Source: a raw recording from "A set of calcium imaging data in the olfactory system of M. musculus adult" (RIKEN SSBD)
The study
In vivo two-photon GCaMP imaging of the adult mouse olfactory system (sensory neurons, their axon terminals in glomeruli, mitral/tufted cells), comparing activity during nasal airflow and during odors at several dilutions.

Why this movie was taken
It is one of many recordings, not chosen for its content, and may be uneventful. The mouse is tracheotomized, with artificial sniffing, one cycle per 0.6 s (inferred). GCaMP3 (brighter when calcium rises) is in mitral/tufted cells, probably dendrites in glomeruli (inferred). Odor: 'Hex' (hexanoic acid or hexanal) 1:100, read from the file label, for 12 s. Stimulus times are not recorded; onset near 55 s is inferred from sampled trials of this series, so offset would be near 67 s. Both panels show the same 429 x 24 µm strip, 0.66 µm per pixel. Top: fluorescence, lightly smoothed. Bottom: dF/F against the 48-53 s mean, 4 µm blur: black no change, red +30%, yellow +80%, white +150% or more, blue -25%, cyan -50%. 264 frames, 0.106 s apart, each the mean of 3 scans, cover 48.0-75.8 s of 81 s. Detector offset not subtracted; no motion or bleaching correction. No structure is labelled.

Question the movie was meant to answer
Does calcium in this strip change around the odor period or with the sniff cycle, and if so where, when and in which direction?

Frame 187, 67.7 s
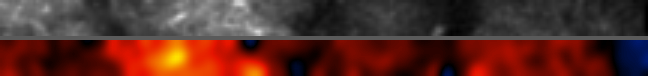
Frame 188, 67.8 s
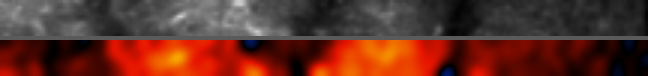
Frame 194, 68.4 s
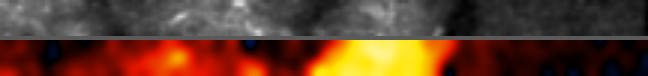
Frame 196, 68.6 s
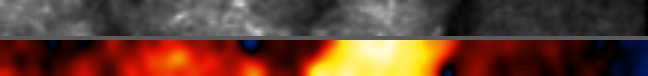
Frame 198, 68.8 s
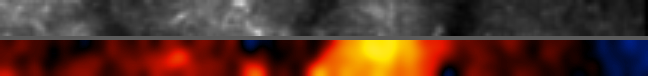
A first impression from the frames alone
One territory skips exactly one sniff near the inferred offset while its neighbour gives a weaker last surge. Seen: both territories pulse together until about 66.7 s. Near 67.2-67.3 s the bright stretch makes a reduced surge to about +95%, but the dim territory makes none and drains to +12% by 67.7 s, then jumps to +43% within one frame at 67.8 s, roughly on the sniff clock. Notes: the same skipped beat occurs in three other trials, so the jolt at 66.9 s is an unlikely cause. Inference: airflow continued, since the neighbour still surged, so the lost beat belongs to this glomerulus's input or local circuit. An odor-free interval alone should not be followed by a larger response. A brief inhibitory volley, depolarization block, or a switching transient that this receptor reads differently are possible.

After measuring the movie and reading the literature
One patch skips one sniff at odor end
In 4 of 4 repeats in one mouse preparation, one patch of the brain's smell centre responded to each of 20 odor sniffs, showed no detectable response to the 21st while its neighbour gave a weaker one, then came back on the 22nd and responded more strongly than it had late in the odor.

First, what could not be tested: there is no valve, airflow or odor record, no blank switch and no offset at another sniff phase, so the cause is open. All four trials are one field in one preparation.

Neighbouring territories, probably mitral/tufted dendrites in separate glomeruli, pulse with every artificial sniff during 12 s of 'Hex'. The first reader reported that at odor end the dimmer one loses a beat while its bright neighbour gives a weaker last surge. This holds in 4 of 4 trials. The dim territory gives 20 beats. The 21st is 0.02-0.04 against 0.66-0.70; the 22nd is 0.88-1.08 and later ones reach 1.3-1.7. The plain rise, with no decay model, is negative at the skip in all four, and unregistered parts of the patch agree; a hidden beat under about 20% would escape. The missing rise is due 12.13 s after the first odor rise, so it is the first sniff after the nominal exposure. A coincident image jump occurs in one trial only; averaging and blur could not remove one beat from one patch alone (inference).

The neighbour's beat is about halved in three trials and only a shoulder in the fourth. A right-hand territory rises at that moment above all 13 late odor beats in three trials and above 12 in the fourth; a left one keeps a beat. Complete loss of air is thus unlikely, but a weakened sniff or a plug of cleaner air remains possible (about 20%).

I lean to adaptation plus residual odor (about 40%). The dim input starts strong and adapts to less than half; a fall in odor could leave it silent for one sniff, after which recovery and lingering odor give large, fading responses. Incomplete clearance after artificial inhalation has been reported (PMC6597857). Against it: recovery is fast, the bright territory's residual tail is small and has no rise on the sniff when dim returns, and the right-hand rise is unexplained. A circuit OFF response is close behind (about 35%): it fits that rise, and OFF and rebound excitation in mouse glomeruli are published (PMC13066794). But no inhibition was measured, and dim drains without falling below its pre-odor level. The reader's circuit inference is therefore possible, not shown.

What is left as new is the one-sniff gap itself, followed by stronger responses; I did not find it described. The source paper could not be read, and its Figure 5 may plot this trace.

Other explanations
1. Bulb circuit OFF response (about 35%): a switch in inhibition at offset silences the dim patch for one sniff, then rebound. For: the right territory's rise exceeds late odor sniffs in 4/4; OFF and rebound excitation of glomeruli are published. Against: no inhibition measured; dim stays above its pre-odor level (minimum dF/F 0.22-0.31), so the drain needs no active silencing; the right-hand rise may be that region's own OFF response.
2. Delivery artefact (about 20%): valve switching weakens one sniff or sends a plug of cleaner air. For: bright is reduced; timing identical in 4/4; no flow record. Against: left and right respond in that window, so complete loss of air is unlikely; a simple loss of flow does not predict a larger rise on the right. Late-odor beat sizes in dim and bright are uncorrelated (r -0.21 to 0.06), so a shared size-threshold rule could be neither fitted nor excluded.
3. Depolarization block alone (about 4%): predicts release, not silence, as odor falls.
4. Motion, focus or frame fault (under 1%): a coincident jump in 1 of 4 trials, the skip in 4 of 4 and in unregistered data.
Valve and sniff phase cannot be separated: onset, clock and skip shift together.

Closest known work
Nearest: PMC13066794 (opened, passages): two-photon imaging of mouse M/T dendrites in glomeruli; OFF responses distinct from and anticorrelated with ON, long-lasting, with rebound; proposes release from inhibition. Same: glomerular M/T activity after offset. Left as new: a single lost sniff between ON and larger post-odor responses in the same territory, 4 of 4 trials; not described in the passages read.
PMC3578271 (opened, passages): OFF responses in juxtaglomerular neurons following offset at three durations. Different cells; single sniffs not described in the passages read.
PMC6397952 (opened, passages): single-sniff M/T responses to concentration change, nearly all lowering rate for a decrement. Same: a step down can weaken the next sniff. Different: spikes, short steps; no stronger return in what was read.
PMC6597857 (opened, passages): artificial inhalation; small transients just after odor attributed to incomplete clearance. No skip in what was read.
PMC4585128, PMC8474650 (abstracts only): habituation of glomerular responses.
PMC3098702: not in the open collection; not used.

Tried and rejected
Motion as cause: rejected; coincident jump in 1 of 4 trials and unregistered patches skip too. Repeated frames: none exact. Decay assumption: skip persists from 0.3 to 0.8 s and without any decay model. Three-scan averaging (0.106 s) and 4 µm blur: too short and too local to erase one 0.6 s beat across the patch while its neighbours keep theirs; the excerpt covers onset to 75.8 s, so it cannot create the gap. Inference from those settings; the raw scans were not available. Total loss of airflow: unlikely, not excluded. Trial jitter to separate valve from sniff phase: failed. Shared threshold on beat size: inconclusive. Pre-odor modulation at the sniff period, 2-7% in dim, bright and right: not distinguished from tissue movement. Earlier bright-tail values from the decay-removed signal are inflated by the raised level; the plain-rise values replace them. A check's printout for FOV2_10 is one cycle off; a check realigns it.

